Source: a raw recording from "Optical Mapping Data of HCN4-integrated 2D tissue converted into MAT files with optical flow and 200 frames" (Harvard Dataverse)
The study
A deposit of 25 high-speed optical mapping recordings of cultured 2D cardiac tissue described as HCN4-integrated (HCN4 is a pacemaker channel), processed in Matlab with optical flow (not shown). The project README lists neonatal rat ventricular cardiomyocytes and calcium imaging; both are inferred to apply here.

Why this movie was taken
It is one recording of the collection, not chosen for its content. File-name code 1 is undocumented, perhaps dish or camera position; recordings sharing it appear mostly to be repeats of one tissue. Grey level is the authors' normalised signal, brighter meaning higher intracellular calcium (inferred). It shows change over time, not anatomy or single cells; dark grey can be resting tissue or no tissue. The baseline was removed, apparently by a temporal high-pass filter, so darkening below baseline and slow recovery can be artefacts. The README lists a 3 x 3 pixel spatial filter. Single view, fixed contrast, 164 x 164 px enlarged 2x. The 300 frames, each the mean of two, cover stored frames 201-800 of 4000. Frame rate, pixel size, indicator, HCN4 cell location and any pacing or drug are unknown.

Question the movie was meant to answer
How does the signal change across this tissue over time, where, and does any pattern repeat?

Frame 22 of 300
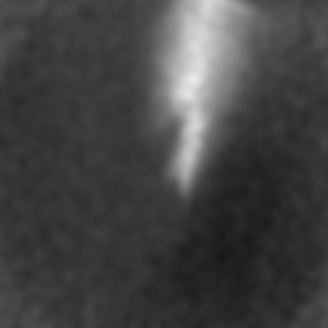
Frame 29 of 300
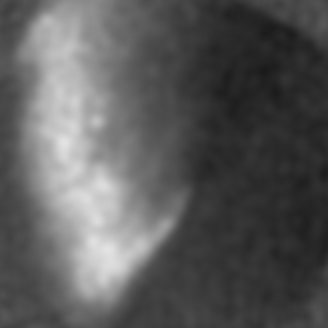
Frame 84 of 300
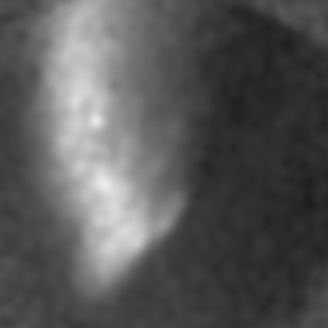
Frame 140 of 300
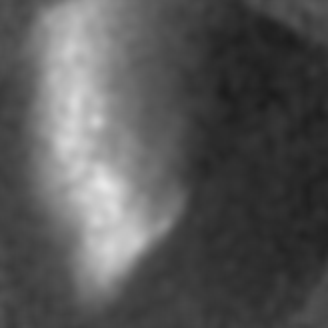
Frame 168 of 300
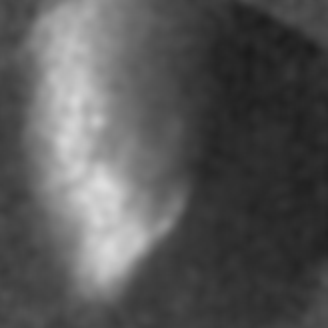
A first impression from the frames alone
A step in the activation front slides along a line roughly parallel to the fast conduction axis, once on each flank per turn. Seen: in frames 22, 26, 77, 137, 248, 274 and 300 the outer cells fire ahead of an inner segment. Ordered by phase of the turn, the step does not stay at one site. It slides obliquely across the flank, roughly parallel to the early limb, until the band fills in. It is weaker in frames 52 and 163, at intermediate phases, so there may be two successive steps rather than one that smooths steadily. In frames 69, 180, 206 and 291 the opposite front also has an outer part that leads, but by eye that step lies farther from the pivot, so the two are not exact rotated copies. Known: in aligned cardiac tissue, weak side-to-side coupling can make transverse propagation discontinuous. Inference: the step may mark a longitudinal seam, where cells on one side conduct along their length before exciting the other side. Smooth anisotropy alone would not readily make a sharp step, and the imperfect symmetry points to real tissue structure.

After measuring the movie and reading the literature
Fixed grain in heart-cell sheet jogs rotating wave
A calcium wave circling in a cultured heart-cell sheet advances with small jogs along the tissue's fast direction, and the fine timing pattern lines up across four recordings of what is probably one sheet although the wave turns around different points; what causes the jogs is untested.

What is untested comes first: there is no image of the cells, so the cause of the jogs is inferred, and the direction-reversal test that could separate the mechanisms did not give the predicted sign flip.

What is seen is firm. One stable rotor turns every 27.88 movie frames, with about 0.06 frame of timing scatter per pixel. On the left flank its front is jogged, and the jog moves along two successive tracks, in frames 21.5-23.5 and 24-27, at 54 and 59 degrees. The fast axis fitted in this movie is 58 degrees, but the other three movies fit 32-41 degrees, so 'parallel' is approximate. The jogs survive odd/even-turn splitting and a threshold change. The right-flank kink is mainly the turning corner of the wave.

The pattern is probably fixed in the tissue. Four of four movies share their amplitude texture in register, so they are probably one sheet. Away from the cores, the fine timing pattern correlates in place in 6 of 6 movie pairs, one barely above its null. The best match lies within 1 pixel of zero lag in 5 of 6, and 4 of 6 exceed their null when both travel directions match. Track A itself recurs in only 1 of 3 other movies and track B in none clearly.

A longitudinal seam is one candidate, not the leading one. Isochrones are not crowded on the tracks. Crowding lies upstream of patch A but is greater downstream of patch B, and upstream wins in only 4 of 8 patches over all movies. In an untuned toy sheet a short seam's shadow vanishes quickly, a long seam's persists only beside it, and a small spot of better sideways coupling leaves a leading jog that runs far along the axis. I therefore withdraw my first reading of short barriers and prefer sideways shortcuts or strips, at about 0.4, with a long seam at about 0.3.

Could processing have made this? Averaging two stored frames and the 3 x 3 filter blur timing and space and would not create moving jogs; a per-pixel temporal filter should not either. Only 600 of 4000 stored frames are shown, so persistence beyond them is unknown. A fixed timing bias is unlikely but not excluded, because the pattern stays positive when transverse travel reverses.

Zig-zag transverse conduction in aligned neonatal rat cultures is already known (PMC5554264). What remains new is narrow: in one tissue, fine structure stays put in recordings with different pivots.

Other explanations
1. Longitudinal seam of weak side coupling (the reader's idea), about 0.3. For: patch A has upstream crowding (2.6 times local mean against 1.47 downstream); a 100-px toy seam gives crowding then a shadow. Against: patch B has more crowding downstream (1.86) than upstream (1.46); upstream exceeds downstream in only 4 of 8 patches over four movies; no crowding on the tracks; a short 20-px toy seam leaves no lasting shadow.

2. Strips conducting lengthwise at different speeds, about 0.1. For: the sign does not flip when transverse travel reverses. Against: along-axis slowness at A and B resembles that of nearby pixels.

3. Voids or slow patches with wakes, about 0.05. Toy wakes fade within about 10 px of the defect in a check, but a 12 x 12 slow patch does give crowding plus a local minimum of 0.39, so they are not excluded for A.

4. Smooth anisotropy plus rotor geometry, or a functional delay tied to the core, about 0.1 for the left steps and favoured for much of the right step. Against on the left: zero-lag repeat with moved pivots. For: A and B do not both recur elsewhere.

5. Fixed timing bias of pixels, or other artefact, about 0.05. For: correlation stays positive when transverse travel reverses. Against: threshold and amplitude tests.

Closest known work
PMC5554264 (opened in passages), nearest. Same: neonatal rat ventricular cultures on aligned nanofibres; experimental and simulated activation maps show zig-zag transverse propagation, with regions of front perpendicular to the overall direction. Differs: paced waves, not a rotor; velocity ratio 1.4-2.6 against about 4.8 fitted in this movie; in the passages read, no test with a moved pivot and no tracking of a step. What is left as new: in one tissue, fine timing structure stays in place in four recordings with different pivots.

PMC6972912 (opened in passages): elongated obstacles give zig-zag paths and slow transverse conduction; simulation only.

PMC6131618 (opened in passages): sparse side-to-side connections make transverse propagation discontinuous; a model of two atrial strands.

PMC4637154 (opened in passages): review stating that septa cause slow, zig-zag conduction.

PMC6438583 (abstract only): conducting pathways in cultures with many non-conducting cells.

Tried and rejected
1. My first reading, short side-to-side barriers casting long shadows, is withdrawn: a 20-px toy seam left no lasting shadow and upstream crowding exceeded downstream in only 4 of 8 patches.
2. Crowded isochrones on the track: absent for A and B.
3. Step carried with the pivot: not supported in 5 of 6 pairs; in 1210 vs 1229 the best lag is (-17,11), r 0.33 against 0.27 at zero.
4. Direction-dependent imprint: not established; transverse reversal gave no sign flip, along-axis reversal was mostly inside the null. The earlier reversed-direction values, -0.13 to 0.49, lie near cores.
5. Right-flank step as a second seam: not supported in main.
6. Toy models are generic and untuned, planar and not rotating; they rank candidates and do not test the tissue.

